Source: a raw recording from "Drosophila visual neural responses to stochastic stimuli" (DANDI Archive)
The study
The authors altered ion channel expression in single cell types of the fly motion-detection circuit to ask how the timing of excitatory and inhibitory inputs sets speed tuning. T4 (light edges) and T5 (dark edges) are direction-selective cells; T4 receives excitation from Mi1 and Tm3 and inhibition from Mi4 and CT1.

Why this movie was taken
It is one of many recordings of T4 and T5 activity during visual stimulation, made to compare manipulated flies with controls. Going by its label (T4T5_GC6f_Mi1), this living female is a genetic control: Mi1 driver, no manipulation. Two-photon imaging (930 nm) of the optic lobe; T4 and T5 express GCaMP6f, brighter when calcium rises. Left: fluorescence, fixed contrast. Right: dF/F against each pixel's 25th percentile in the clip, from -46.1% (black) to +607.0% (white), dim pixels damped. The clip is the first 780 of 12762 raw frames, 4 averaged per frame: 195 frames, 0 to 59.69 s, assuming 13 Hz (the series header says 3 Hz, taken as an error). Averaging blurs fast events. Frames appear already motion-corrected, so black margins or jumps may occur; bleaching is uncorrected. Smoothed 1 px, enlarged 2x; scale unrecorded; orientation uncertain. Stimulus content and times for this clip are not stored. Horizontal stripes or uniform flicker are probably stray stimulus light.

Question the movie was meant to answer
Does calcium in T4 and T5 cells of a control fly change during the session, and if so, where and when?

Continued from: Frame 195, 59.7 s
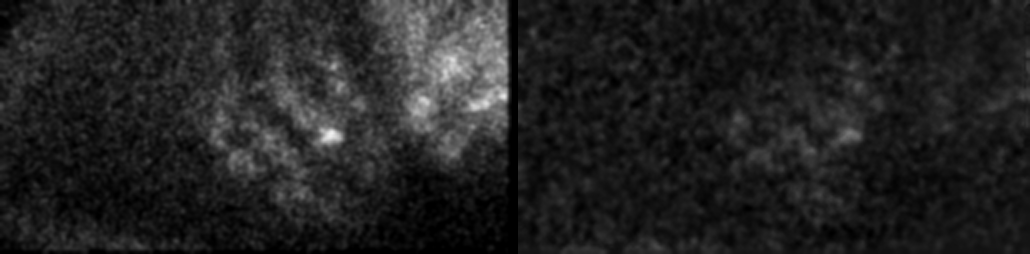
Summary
T4 and T5 neurons compute motion direction by combining excitation and inhibition offset in space and time; when a preferred edge passes, they depolarize, calcium enters and GCaMP6f brightens. Here their terminals alternated between rest and short bouts of calcium in four curved bands, probably the four lobula plate layers. Patches in the tapered half of the bands flared in place at 0.6–10.2 s. A wave then ran along the outermost band, away from the tapered ends, at 11.7–13.5 s. The outermost and third bands carried one the same way at 23.7–25.5 s. The second band carried a wave toward the tapered ends at 32.3–34.5 s, and the second and innermost bands did so at 44.9–46.5 s. All four bands then stayed strongly active until about 52 s, and weaker scattered activity returned at 57.8–59.7 s. Edges crossing successive retinotopic columns probably drove the waves. The bright region, probably cell bodies, held a slower signal: its tip at about 3–9 s, other patches peaking near 28 and 52 s.

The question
Yes: calcium in this control fly's T4/T5 cells changes repeatedly, mainly in the curved bands. The clearest responses are at 0.6–2.5, 8.3–10.2, 11.7–13.8, 23.7–26, 32.3–34.5 and 44.9–51.5 s; quiet periods include 15.4–23.4 and 35.4–44.6 s. Each wave favours particular bands, and the strongest waves in one band keep one direction. The movie answers where and when clearly for the bands. The bright region also changes, roughly doubling or more in places, but part of that could be movement in depth. Three other control flies also respond in brief bouts separated by rest, several at similar times (near 9–15, 24–27, 32–36, 45–49 and 57–60 s, though not every fly has each). This suggests a shared stimulus sequence, although none is stored. Without stimulus times or manipulated flies, the movie cannot establish direction or speed tuning, or any effect of channel expression. It also covers only the first minute.

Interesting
1. Neighbouring bands carry strong waves in opposite directions: outermost and third away from the tapered ends, second and innermost toward them. This matches lobula plate layers 1–4, which represent front-to-back, back-to-front, upward and downward motion [PMC5997761]. I am fairly sure of the pattern, less sure of the layer numbers, and the selectivity is not absolute: the other bands join late and weakly after 24 s, and strongly after 46 s. Test: single edges in four directions, with anatomical registration.

2. After the 46 s wave, all four bands stay active for about five seconds, although the 34 s wave cleared in 1.2 s. Continued mixed or flickering input could explain this, or slow depolarization of the cells. The difference is clear; the cause is a guess. Test: repeat the same edges with and without a following blank screen.

3. The bright region rises slowly after bouts that involve the two bands next to it, but not after single-band waves at 12 and 34 s. T4 and T5 cell bodies lie in the lobula plate cortex [PMC6797552], so slow cell-body calcium is likely; movement in depth is the main alternative. My confidence is moderate. Test: image volumes with a calcium-insensitive fluorophore while repeating identical stimuli, and identify cell bodies with a nuclear marker.

